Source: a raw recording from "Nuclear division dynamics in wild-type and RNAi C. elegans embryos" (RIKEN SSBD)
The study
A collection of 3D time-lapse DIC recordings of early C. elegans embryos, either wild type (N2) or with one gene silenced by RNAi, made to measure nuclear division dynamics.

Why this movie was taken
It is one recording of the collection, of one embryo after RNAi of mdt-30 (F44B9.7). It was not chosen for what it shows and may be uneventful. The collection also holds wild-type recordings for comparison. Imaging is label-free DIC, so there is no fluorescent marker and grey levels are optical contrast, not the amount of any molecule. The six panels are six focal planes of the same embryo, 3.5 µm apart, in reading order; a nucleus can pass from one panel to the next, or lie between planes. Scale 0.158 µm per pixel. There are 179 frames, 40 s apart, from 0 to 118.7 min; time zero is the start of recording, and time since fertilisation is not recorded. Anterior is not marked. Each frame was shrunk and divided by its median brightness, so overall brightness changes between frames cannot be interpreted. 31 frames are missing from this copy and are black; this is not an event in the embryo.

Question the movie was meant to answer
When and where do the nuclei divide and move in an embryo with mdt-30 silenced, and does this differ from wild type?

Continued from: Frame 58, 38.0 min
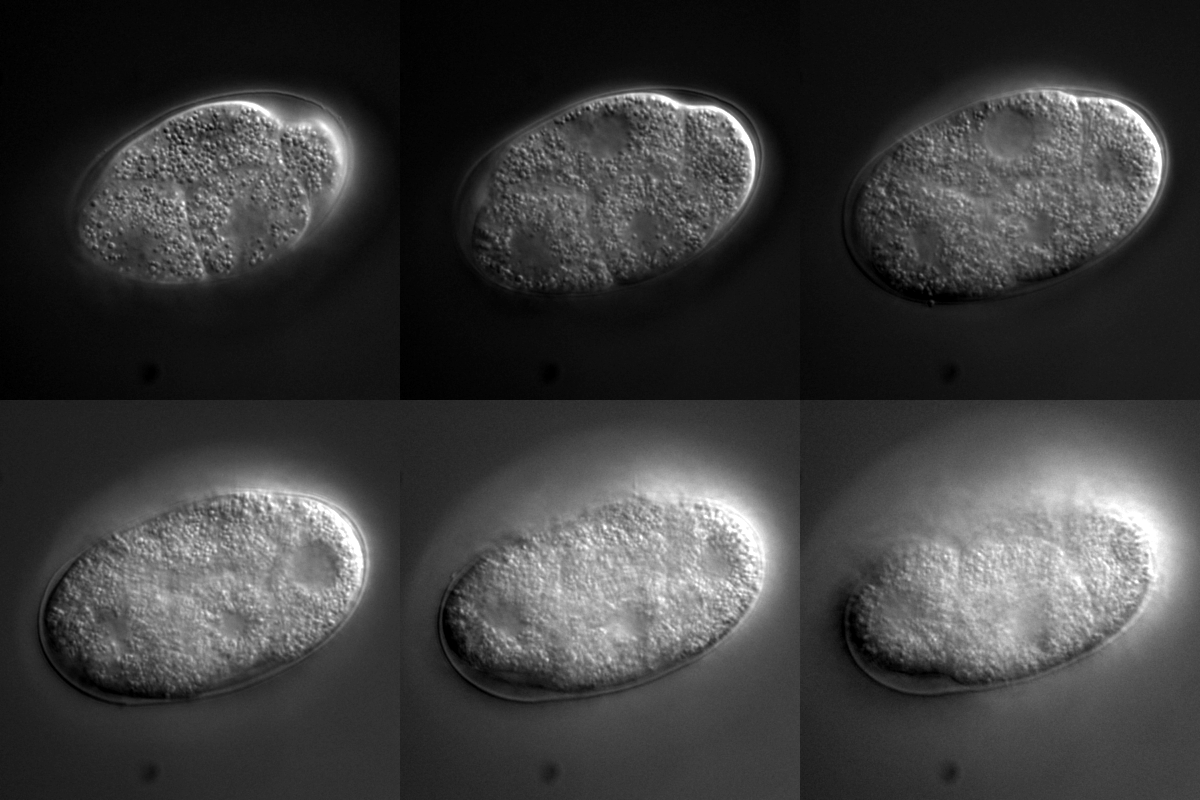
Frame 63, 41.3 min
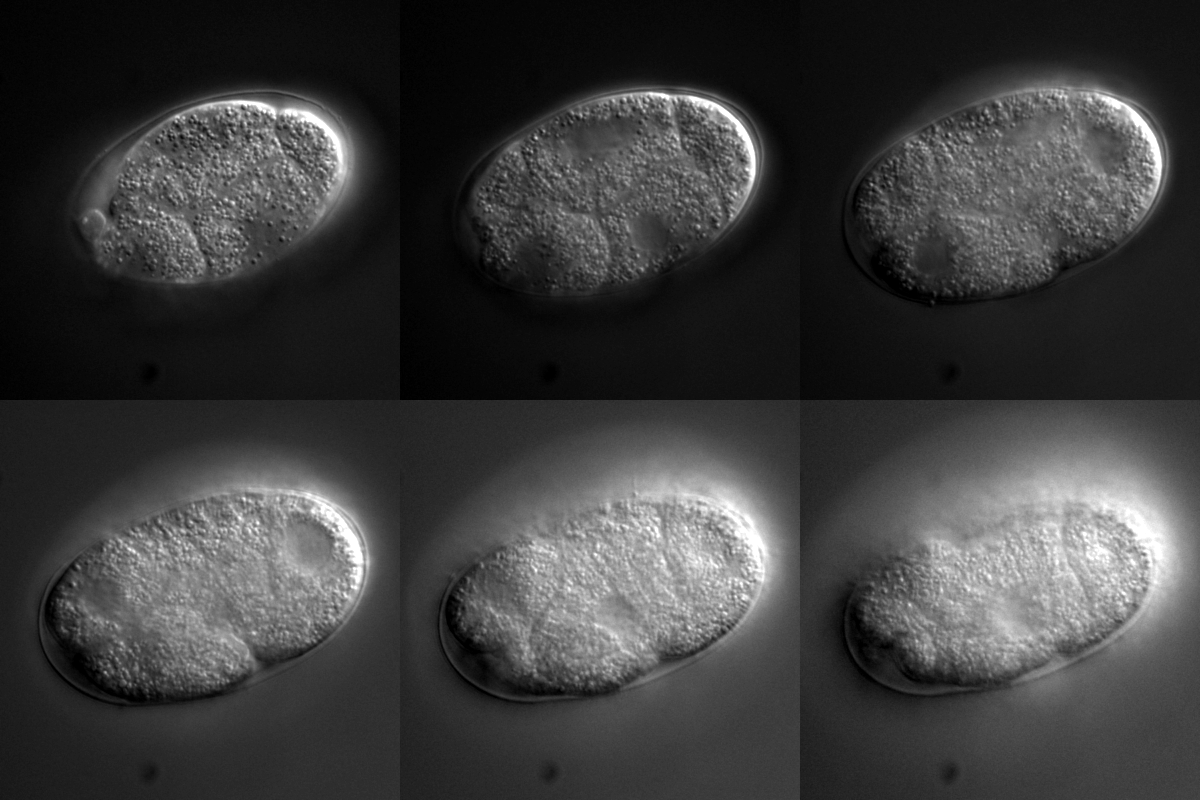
The AB daughters complete cytokinesis, giving the six-cell embryo, while EMS enters mitosis. The shallow and deep siblings now have distinct outlines: boundaries emerge in the deep planes from 38.7 to 40.0 min, and by 41.3 min the dorsal and anterior cells are separated by curved junctions. Smooth areas within these daughters are probably reforming nuclei.

The siblings also shift apart along the long axis. The shallow anterior daughter has withdrawn from the anterior pole, exposing a small round body consistent with the polar body, while its deep sibling fills that end. This strengthens the chiral skew noted earlier, with the deep side probably left. Rounding after division and a new dorsal notch suggest contacts are still rearranging.

EMS's round nucleus loses its outline around 39.3–40.7 min, leaving a flatter smooth area stretched along the embryo's length, probably an assembling spindle. P2's nucleus remains intact. This AB–EMS–P2 order is wild-type-like, with no clear *mdt-30* defect.

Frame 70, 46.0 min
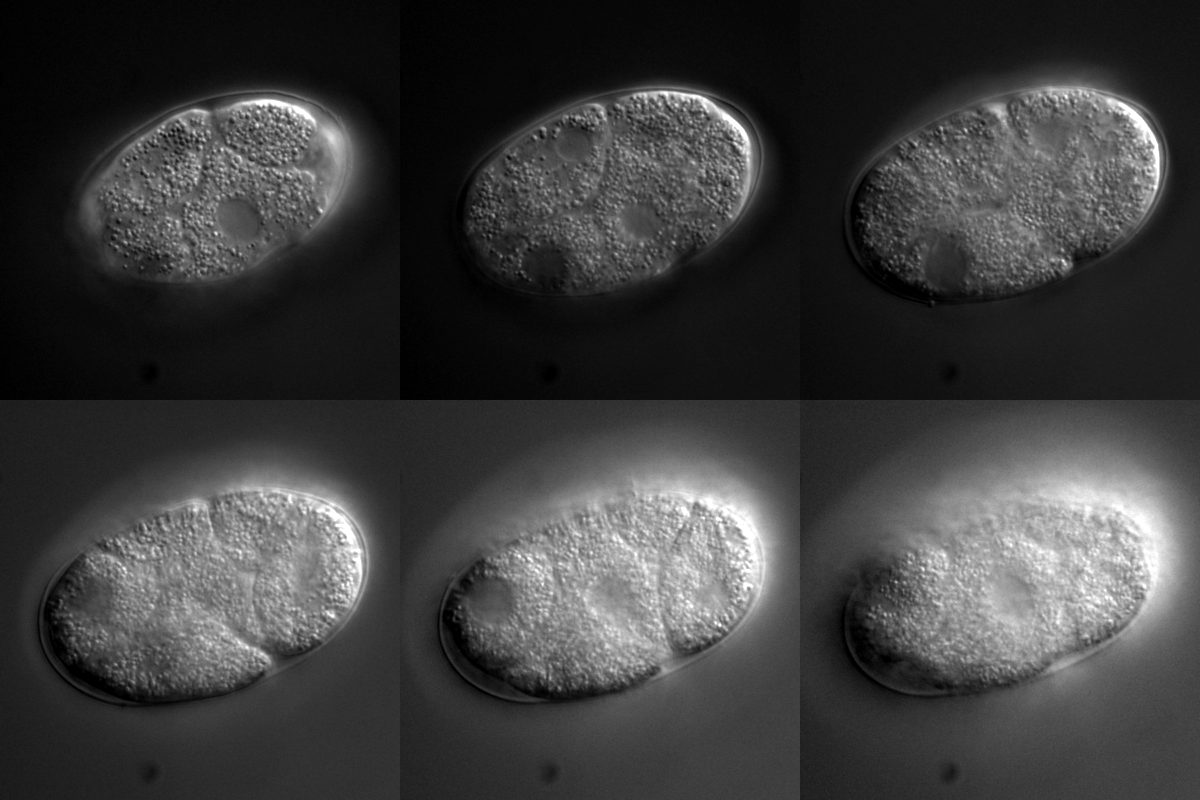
EMS has divided along the embryo's long axis, giving a seven-cell embryo with anterior MS and posterior E. A ventral furrow indents EMS by 42.7 min, deepens by 44.0 min, and becomes a clear boundary by 44.7 min. Round nuclei are visible in both daughters by 46.0 min. In wild type, Wnt and Src signals from P2 orient this spindle and polarise EMS for endoderm fate. The division axis seen here suggests the orientation step worked, but says nothing about fate.

P2 has followed into mitosis. Its nucleus is plain at 42.7 min and loses its outline by about 44.0–44.7 min. A granule-poor, elongated zone remains, probably a spindle; separate daughters are not evident.

The four AB granddaughters have rebuilt large, round nuclei at different depths and remain in interphase.

The AB–EMS–P2 sequence still looks wild-type-like. E may test *mdt-30* more strongly, because in wild type gut specification and E-daughter ingression require zygotic transcription.

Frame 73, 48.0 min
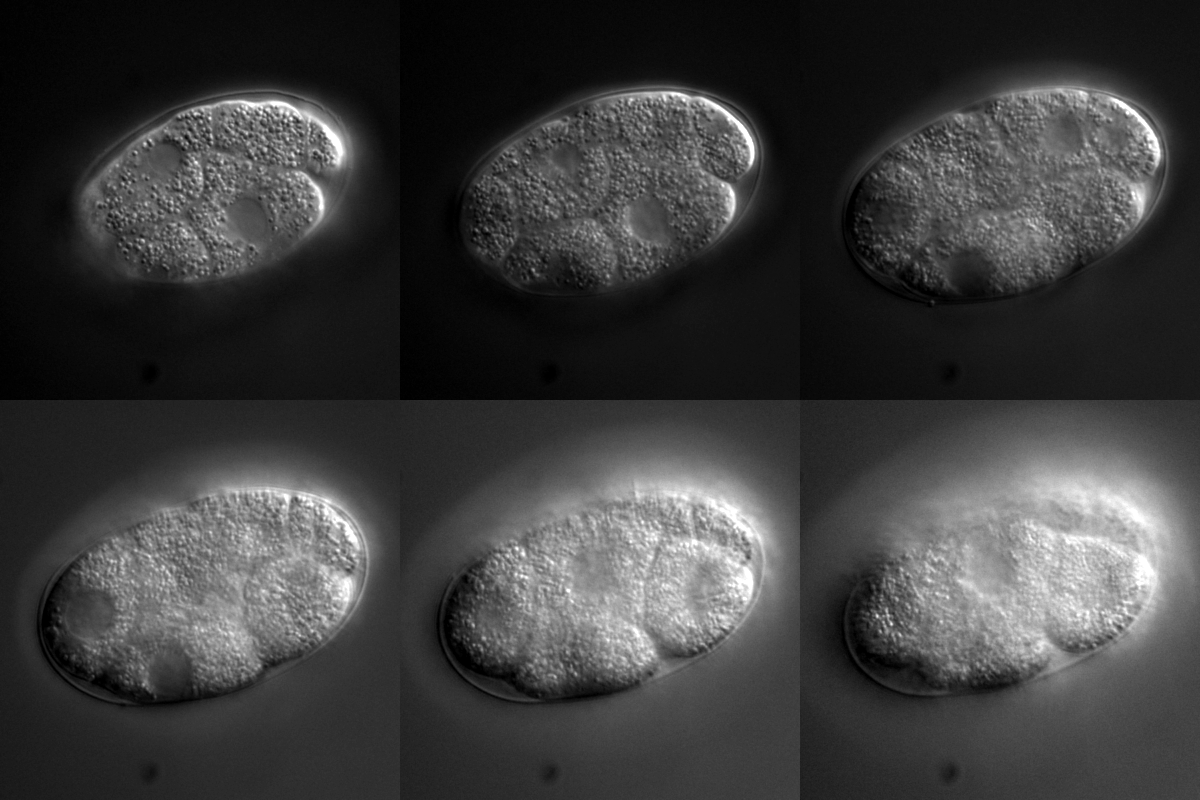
P2 has divided, giving an eight-cell embryo. Its granule-poor mitotic zone lay in the fourth and fifth planes at 46.0 min, when the posterior end was still smooth. By 46.7 min a deep cleft cuts in there through most planes, fast enough to be an actomyosin furrow. A fibrous, granule-poor link crosses the division site in the fourth plane, probably the spindle midzone. The ventral daughter, P3, shares a new straight boundary with E, and its nucleus is just becoming visible beside E's in the third plane at 48.0 min. The dorsal daughter, C, rounds up more deeply, with its nucleus sharpening in the fifth plane. In the shallowest planes the same cleft also parts P3 from ABpr.

On the dorsal side, ABar rounds and bulges outward while its nucleus lies deeper, and MS's nucleus moves up into the shallowest plane. Relaxation after cytokinesis and adhesive remodelling could explain these shifts, as could the start of a turn of the cells around the embryo's long axis.

The AB granddaughters' nuclei remain intact, with no clear mitotic entry. P2 follows EMS by about 4 min, preserving the wild-type-like order.

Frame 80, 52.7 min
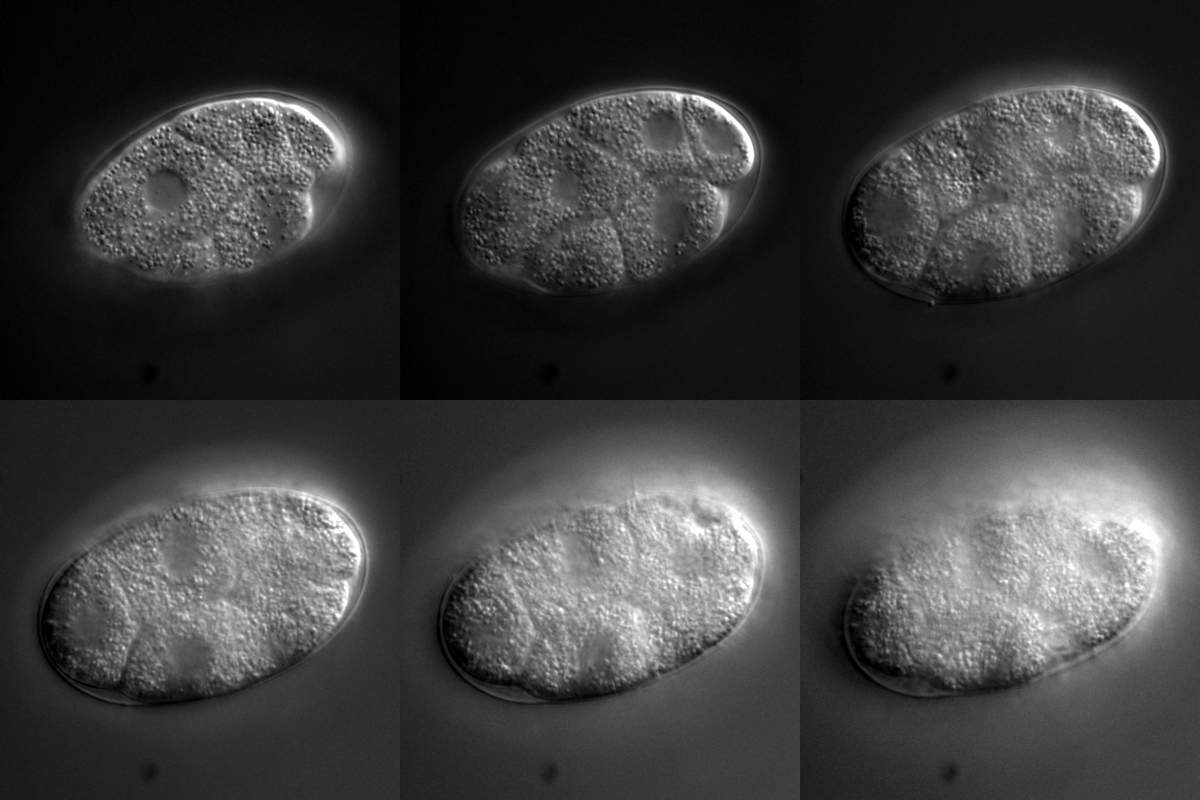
P2's daughters settle into interphase while the cells turn around the embryo's long axis and the AB granddaughters enter mitosis. The two nuclei side by side in the second plane, separated by a sharp boundary, are E's and, at the posterior end, P3's. C's large nucleus lies deeper, in the fifth and sixth planes, behind the posterior cleft.

Several nuclei shift together: MS's is now in the shallowest plane, ABar's has sunk into the fourth, and ABpl's rises from the sixth plane while moving about 7 µm toward the ventral side. The ventral side is therefore turning toward the shallow planes. Chiral rearrangement after the skewed AB divisions could cause this, or the whole embryo may roll inside its shell. ABar keeps sharp, straight junctions with its neighbours as dorsal notches fill, consistent with adhesion.

ABal's and ABar's nuclei shrink and soften by 52.7 min and ABpr's becomes elongated, while the shallow MS nucleus stays crisp. This places AB-granddaughter breakdown about 18 min after that of the AB daughters. *mdt-30* RNAi still shows no clear defect.

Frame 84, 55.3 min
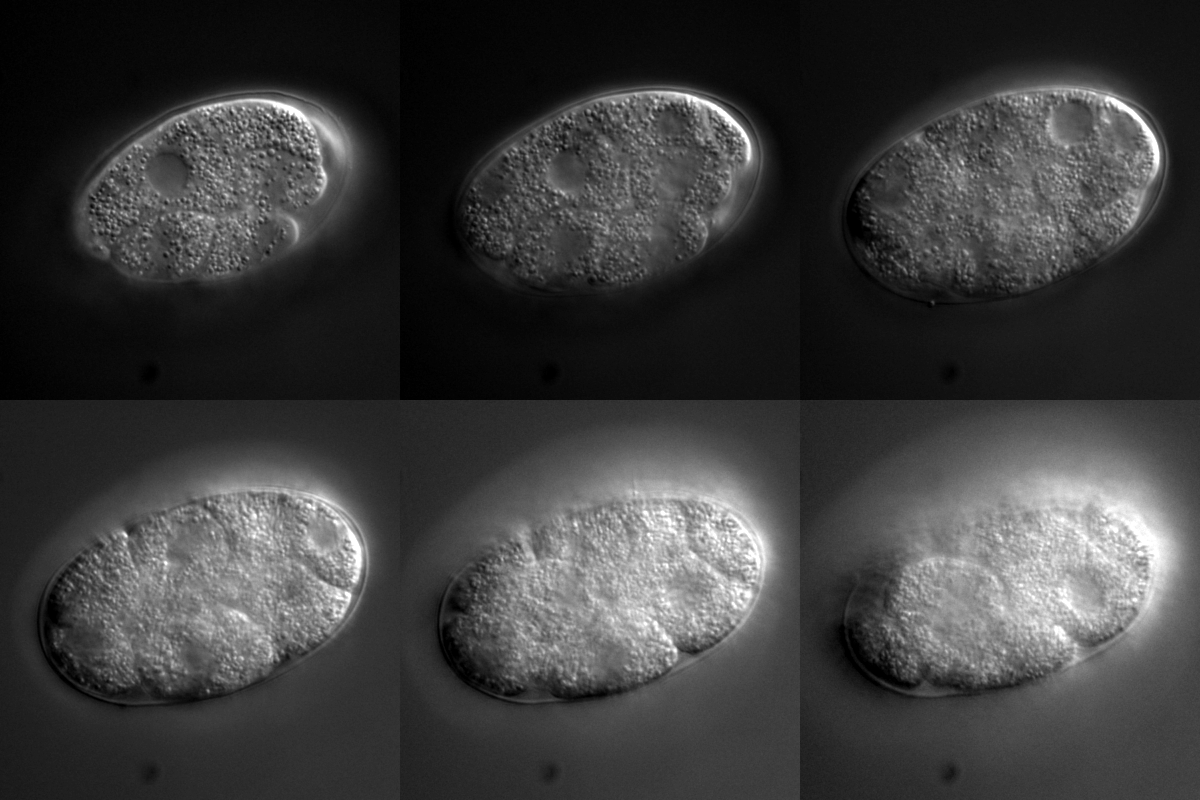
The AB granddaughters divide together, while MS, E, P3 and C stay in interphase. By 54.0 min ABar's, ABal's and ABpr's nuclei have given way to small or elongated granule-poor zones, probably spindles. Two notches then indent the dorsal side in the deep planes by 54.7 min, and a cleft opens on the anterior-ventral side by 55.3 min. At the same time, a rounded cell with a broad granule-poor centre emerges in the deepest plane, and the middle-plane boundaries blur. Mitotic rounding and actomyosin furrowing explain this speed, although the individual furrows cannot all be traced.

E's and P3's nuclei, side by side until now, remain round and distinct but move deeper, E's into the third plane and P3's into the fourth, as dividing neighbours push on them. C's nucleus stays intact in the deepest planes. The crisp shallow anterior nucleus also persists. It can be followed from MS's position after EMS divided, so MS, like the other non-AB cells, sits out this round.

This cleavage comes about 18 min after that of the AB daughters, within the range of wild-type recordings (14–17 min), or barely above it, so it gives no clear *mdt-30* defect.

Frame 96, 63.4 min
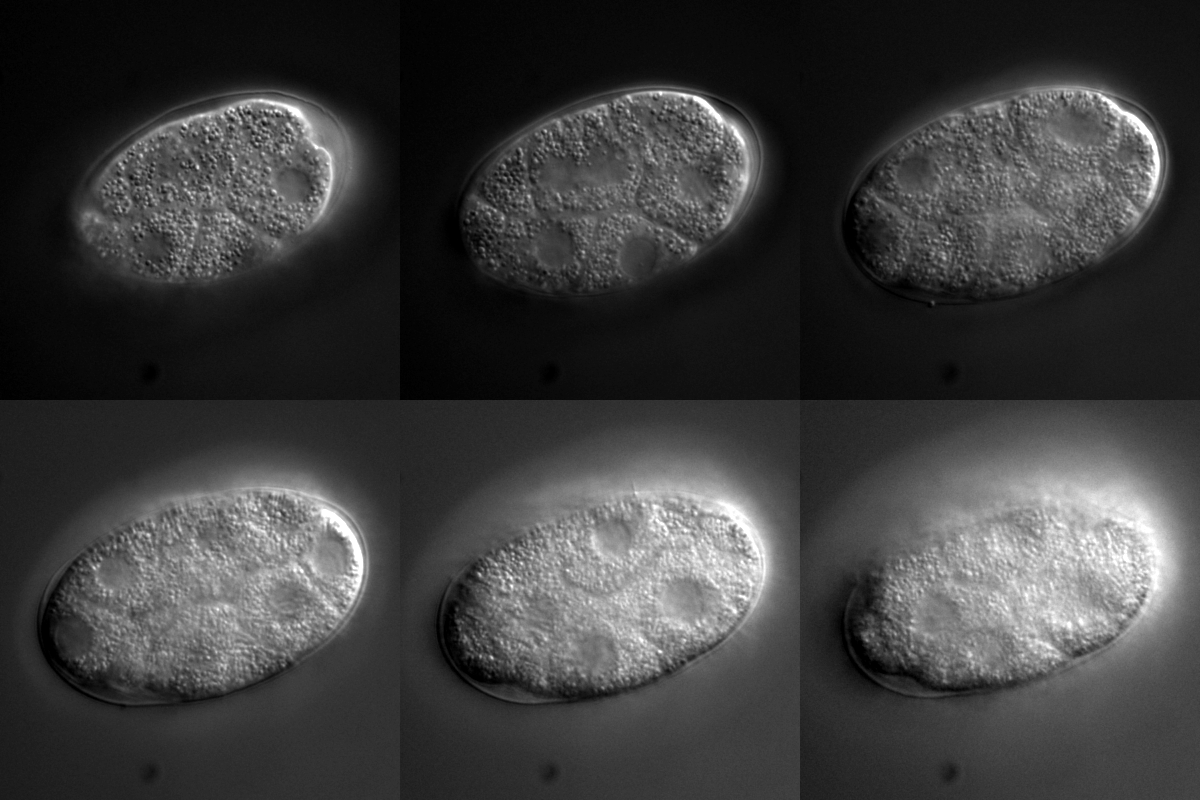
The AB granddaughters have completed their round of division and are back in interphase, while MS, and probably E, now enter mitosis. The rounded cell in the deepest plane loses its ball-like outline by 56.7 min, and a nucleus appears in that area by about 58–59 min. Other AB nuclei sharpen at the anterior end and along the side opposite MS and E, including two side by side in the second plane by 60.7 min. Straight junctions then form, consistent with relaxation after cytokinesis and renewed adhesion. Eight AB cells plus MS, E, C and P3 make twelve, though not all can be counted.

MS's shallow nucleus, which sat out the AB division, roughly doubles in outline and loses its sharp edge around 61–62 min. By 63.4 min a granule-poor zone lies lengthwise in that cell, probably a spindle. E's nucleus in the third plane also broadens by 63.4 min, suggesting it follows closely. P3's nucleus, in the fourth plane, and C's, in the fifth, are still distinct. MS and E dividing after AB and before C and P3 is the wild-type order, with no clear *mdt-30* defect.

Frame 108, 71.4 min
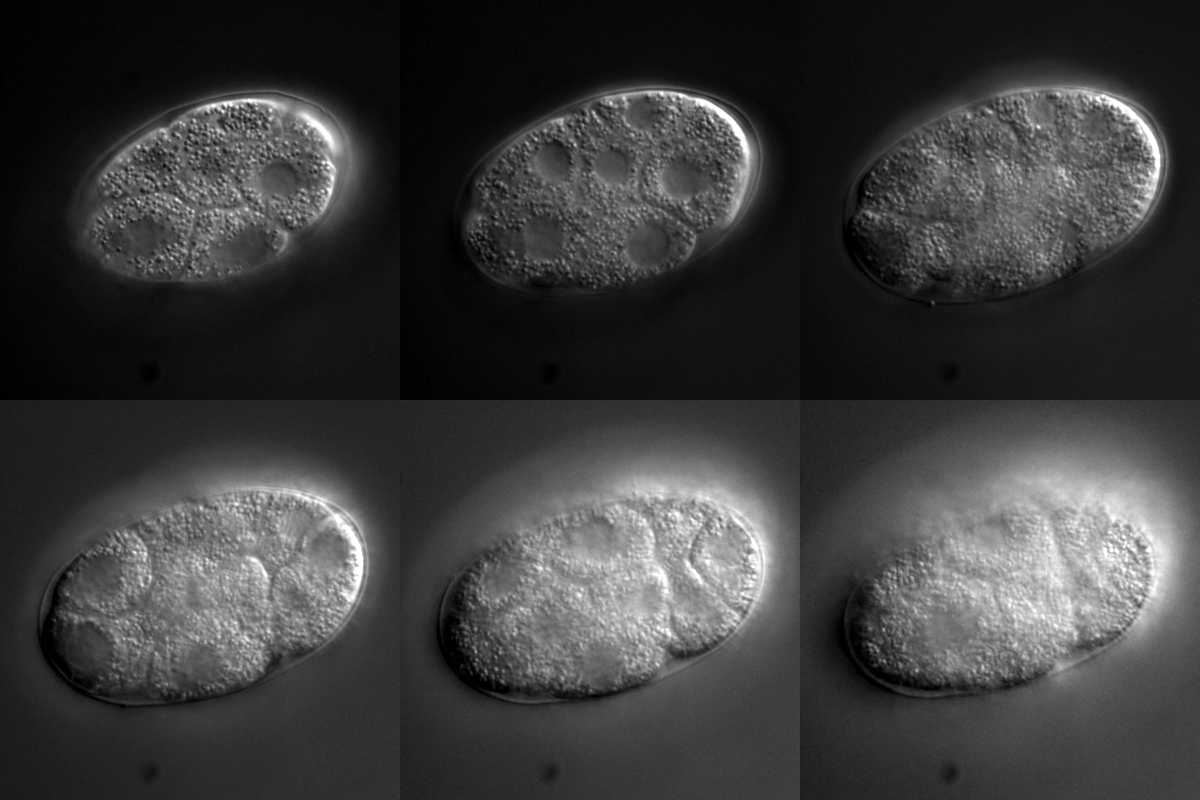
MS and E have both divided within a few minutes, and their four small daughters are back in interphase. By 66.0 min two compact nuclei replace the lengthwise spindle in MS, and notches cut the nearby outer surface. A second small pair sharpens by 67.4–71.4 min where E's broad nucleus lay, one in the second plane and the other a little deeper. The missing frames hide both anaphases.

C follows. Its nucleus, deep in the posterior, is clear at 63.4 min, fades from 66 min and is lost by about 69 min, as a cleft deepens on the nearby surface and a new boundary runs across the deep planes. Individual daughters of C are not yet clear. By 71.4 min curved boundaries isolate a rounded posterior cell that still contains an intact nucleus; this is P3, which has not divided.

Large AB nuclei broaden and some lose crisp outlines, probably nearing their next mitosis. The MS, E, then C order remains wild-type-like. In wild type, the E daughters' longer cycle and ingression require zygotic transcription, so they test *mdt-30* next.

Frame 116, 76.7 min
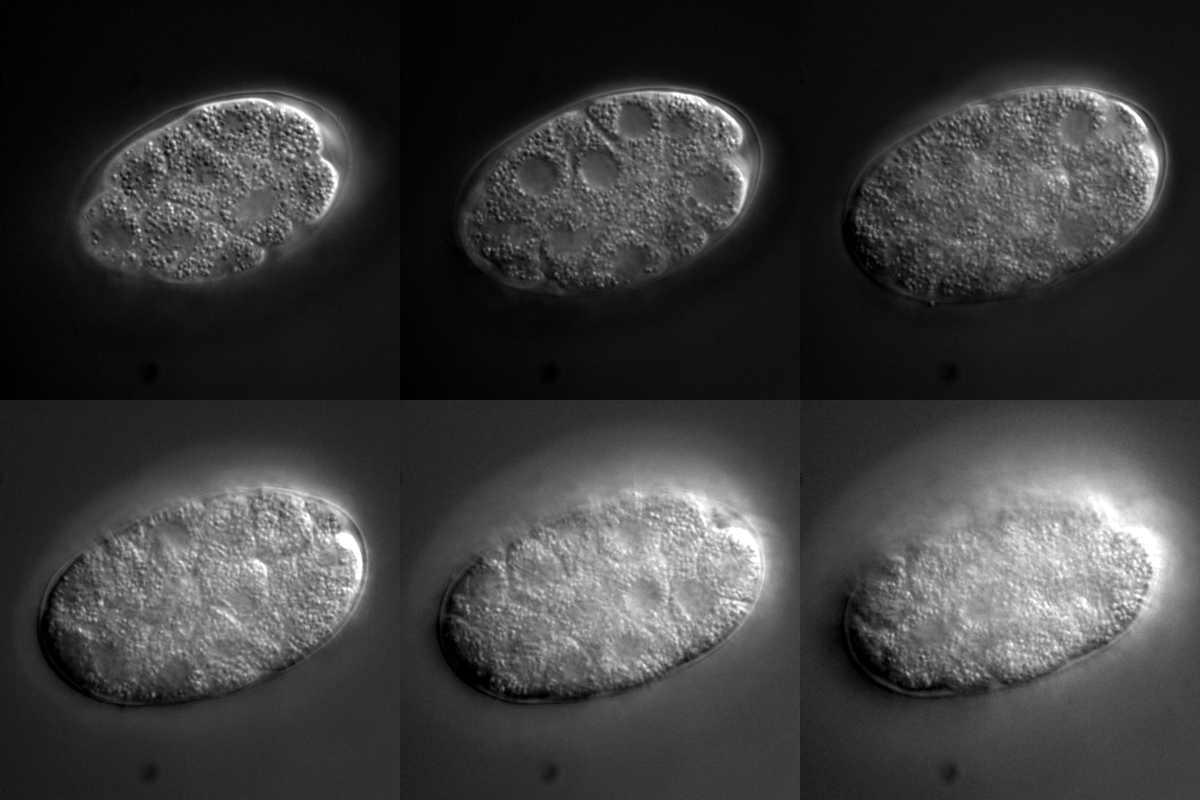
The eight AB descendants go through another largely synchronous mitosis, which would raise the AB lineage to sixteen cells. The large shallow AB nuclei are distinct at 71.4 min. One starts to blur at 72.0 min, and by 74.0 min two have given way to elongated granule-poor zones, probably spindles. An outer-surface notch appears at 74.7 min and is a deep cleft by 76.7 min. Smaller smooth areas lie in the cells around it, consistent with actomyosin cytokinesis and nuclear reformation. Missing frames and blurred deep boundaries prevent a full count.

The four compact nuclei assigned to the MS and E daughters stay round and nearly stationary throughout, so lineage-specific cycle control persists. Neither E daughter shows clear ingression yet.

The rounded posterior cell, P3, loses its nucleus between about 73 and 75 min and its outline softens, so P3 is probably dividing at nearly the same time. Beneath it, two nuclei lie side by side at 76.7 min, probably C's daughters, though their boundary and separate appearance leave sisterhood uncertain.

This round follows the last by about 20 min. That is within the 16–21 min of wild-type recordings, with no clear *mdt-30* defect.

